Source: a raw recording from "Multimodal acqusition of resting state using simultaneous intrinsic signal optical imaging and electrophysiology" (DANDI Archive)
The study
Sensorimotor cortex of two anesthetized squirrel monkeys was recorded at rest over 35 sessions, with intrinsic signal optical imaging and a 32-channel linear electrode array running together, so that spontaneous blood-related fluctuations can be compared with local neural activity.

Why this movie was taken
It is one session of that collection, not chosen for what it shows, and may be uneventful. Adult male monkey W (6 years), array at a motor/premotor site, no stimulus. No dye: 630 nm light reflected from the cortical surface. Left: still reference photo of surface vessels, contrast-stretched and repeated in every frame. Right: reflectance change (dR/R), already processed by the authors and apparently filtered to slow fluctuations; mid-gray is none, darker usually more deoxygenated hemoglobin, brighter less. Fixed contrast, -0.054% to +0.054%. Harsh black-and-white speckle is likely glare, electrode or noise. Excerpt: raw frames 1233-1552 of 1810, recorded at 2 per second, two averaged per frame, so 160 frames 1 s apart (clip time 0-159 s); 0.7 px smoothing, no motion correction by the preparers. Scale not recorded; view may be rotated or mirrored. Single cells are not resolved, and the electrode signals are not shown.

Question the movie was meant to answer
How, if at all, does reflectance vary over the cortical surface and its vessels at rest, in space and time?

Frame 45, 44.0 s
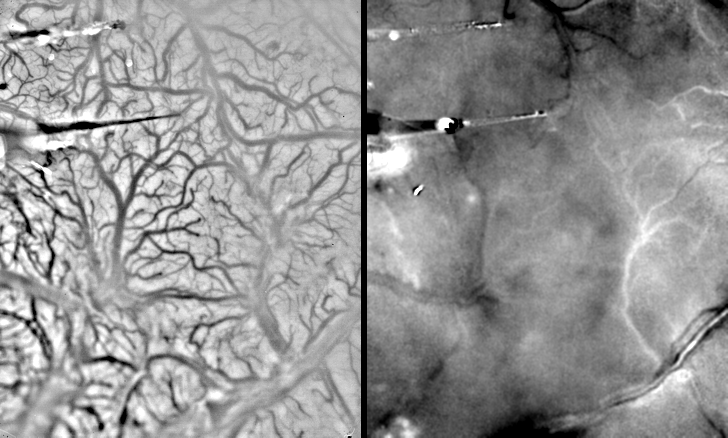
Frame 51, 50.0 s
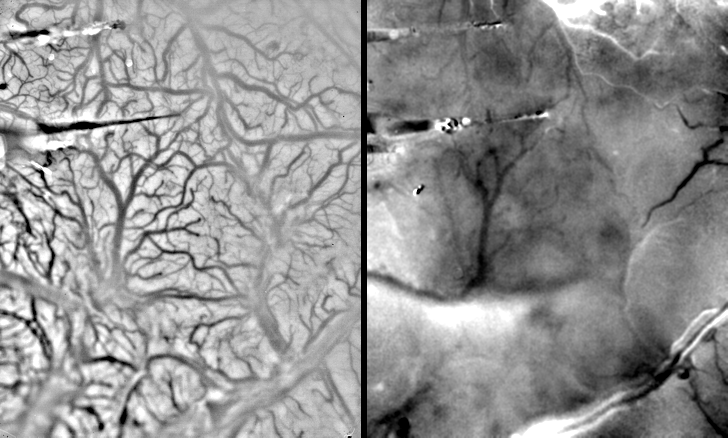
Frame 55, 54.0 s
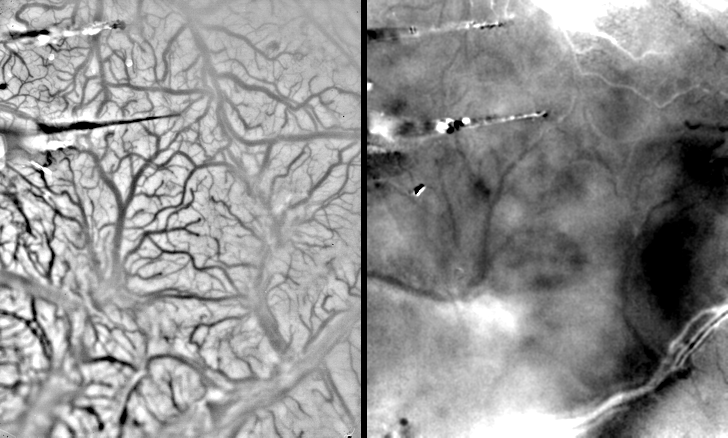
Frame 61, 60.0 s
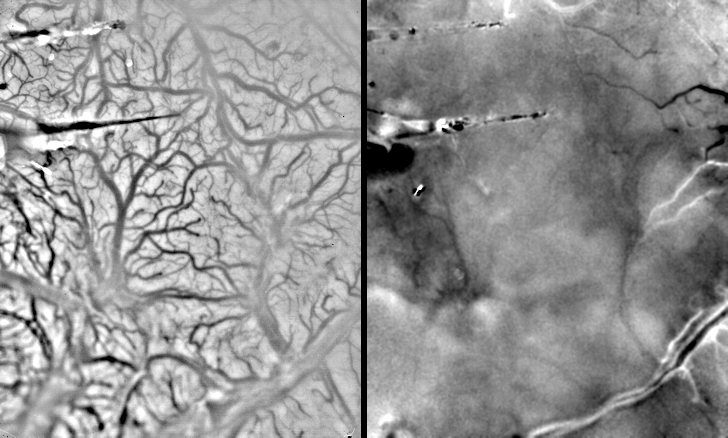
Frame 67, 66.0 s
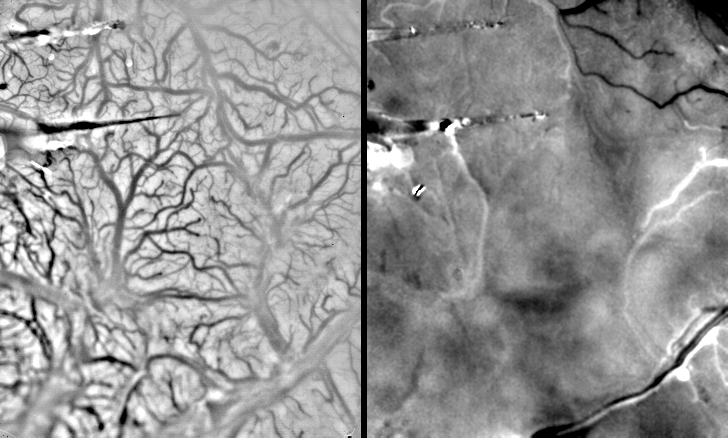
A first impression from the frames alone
Control of the stem's signal appears to switch between feeders. The stem does not always follow the tributary with the strongest signal. At 78-81 s the outer tributary is bright while the second tributary and stem are dark. At 49-50 s the outer tributary is strongly dark but the stem is faintly bright. At 149-154 s the outer tributary is strongly bright while the stem stays faint or dark. At 113-118 s, by contrast, the stem is dark like the outer tributary although the line entering from above is bright, and at 159 s tributary and stem are both bright. Simple fixed mixing could produce some of this, but changing flow fractions between feeders could too. Resting oxygenation may therefore act as a natural tracer from which relative venous inflow could be estimated.

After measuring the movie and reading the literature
One branch dominates a brain vein's resting signal
In three of four recordings of the same vein in one resting squirrel monkey, the signal in the vein's trunk mostly followed one side branch, and switching of control between branches was not shown although it could not be ruled out.

The vein gathers an outer tributary, a second tributary and a fan of small branches into a curved trunk. The first reader saw that the trunk does not always follow its strongest-looking feeder and proposed that control switches between feeders.

A decisive test of switching was not possible: there is no flow measurement, only excerpts were available, and with about 16 independent samples the surrogate test had power of at most 0.53 in the main movie. It gave borderline results (p 0.05-0.10). Switching is therefore not shown, and not excluded.

The mismatches themselves are real. Those at 49, 79 and 150-154 s share a simple reading: the trunk goes with the second tributary. The correlation is 0.89, and the trunk takes the second's sign in 8 of 8 opposing frames, from 2 episodes. Two fixed weights (0.08 and 1.02) predict held-out trunk signal at R2 0.76; drifting weights give 0.76, 0.75 and 0.63. Across four recordings of this vein in one monkey, the trunk follows the second during opposition in 16 of 21 frames; other4 is the exception (3 of 8), and there the outer weight is 0.39. The second's weight at the upper trunk is 1.02-1.16 in all four, but lower down it ranges from 0.34 to 1.42.

The mixture is incomplete. At 113-118 s the trunk is dark while the second is near zero, and residuals of about 0.01% also occur at 105 and 159 s. Adding feeders does not reliably help.

Why the strong outer signal nearly vanishes at the junction is untested. Unmixed streams are one possibility. In other4 a left lane of the trunk follows the left feeder and a right lane does not, without any filtering of mine (r 0.63 against -0.26, 7 of 8 blocks) and by eye. The same test fails in other6 and in the main movie, and the trunk upstream of that feeder already correlates with it, so the stream belongs at most to left-side feeders together. One supporting recording of three is not a general result.

Could processing have made this? The displayed data are the authors' filtered dR/R, averaged in pairs and smoothed by 0.7 px. Temporal filtering lengthens events and inflates correlations. A two-dimensional view cannot separate layers in depth. My spatial high-pass creates halos, and explains why other6 looked clearer than it is. Clipping affects mainly the outer tributary. These could alter weights, but would not by themselves make the trunk choose the weaker feeder.

Label-free haemoglobin video already shows unmixed streams in episcleral veins (PMC6876656). The record does not mention this junction, and no source paper was found. The finding as written is mostly an unequal, roughly steady mixture.

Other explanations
1. Real changes in flow fraction between feeders (about 20%, possibly alongside the mixture). For: the borderline results listed above and the different outer weight in other4. Against: no held-out gain with two feeders; in the main movie the stem never follows the outer against the second (0 of 8 frames). Low power.

2. Hidden or deep feeder with fixed weights (about 50% as a contributor). For: residuals at 105 and 159 s when several small feeders are bright; a seven-feeder fit reaches held-out 0.88, though with negative, unphysical weights. Against: five non-negative feeders do not improve held-out stemA (0.75 against 0.76).

3. Unmixed side-by-side streams, so that the visible line samples only part of the flow (about 50% as a contributor). For: in other4, unfiltered, the left lane minus its own-side tissue follows the left lateral feeder (r 0.63, phase-random p 0.0005) and the right lane does not (r -0.26); this ordering holds in 7 of 8 blocks, and the streams are visible in unfiltered frames. Against: the same test fails in other6 (r -0.06, 2 of 8 blocks) and main (r -0.04, 3 of 8). In other4 and other6 the trunk above the feeder's entry already correlates with it (up to 0.82 and 0.85), so the stream cannot be assigned to that one feeder.

4. Processing, motion or halo (about 10%). See full report.

5. Arteries with vasomotion (about 5%): branches vary independently, unlike a shared arterial source.

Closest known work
Nearest opened: PMC6876656. Haemoglobin video imaging of human episcleral veins shows aqueous running as a separate column within a laminar venous column. Same: label-free haemoglobin contrast shows unmixed streams in a vein. Different: eye, clear fluid against blood, no oxygenation, no feeder weights. Left as new: steady feeder weighting of spontaneous reflectance at one cortical venous junction, and side-by-side streams there in one recording.
PMC5643486 (opened): retinal and cortical fluorescein flow dynamics in rat; the words laminar and streams were not found.
PMC3502464 (opened) and PMC7873496 (opened): retinal venous oximetry; the words laminar, streaming and mixing were not found.
Laminar venous filling in retinal fluorescein angiography is textbook knowledge, recalled and not tested here. Ten searches found nothing on oxygenation streams at a pial venous confluence.

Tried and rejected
- Lags: stem against outer +1 s, second 0 s, loop -1 s; no useful transit delay at 1 s sampling.
- The "finger" trace (r -0.82 with the stem) is probably contaminated by its background flank near the stem, and was dropped from the non-negative fits.
- All-feeder non-negative fits in other6 lower held-out R2 (stemA 0.45 to 0.29), so extra feeders do not help everywhere. Two-feeder R2 for other6 stemA is only 0.53, and for other4 stemB 0.53 (second weight 0.34).
- Filtered streams in other4 and other6 (r 0.89 and 0.93; 0 of 131 circular shifts as high, but the shifts are not independent) were first read as two clear repeats. The unfiltered test kept only other4.
- The raw left-lane/right-lane correlation is positive (0.41 to 0.80). The negative values of -0.64 to -0.79 in a check come after spatial high-pass and were not used as evidence.
- The main movie's left feeder matches no stem lane (p=0.45).
- Outer and second streams peak about 1 px apart in all four movies, near the smoothing limit; not relied on.

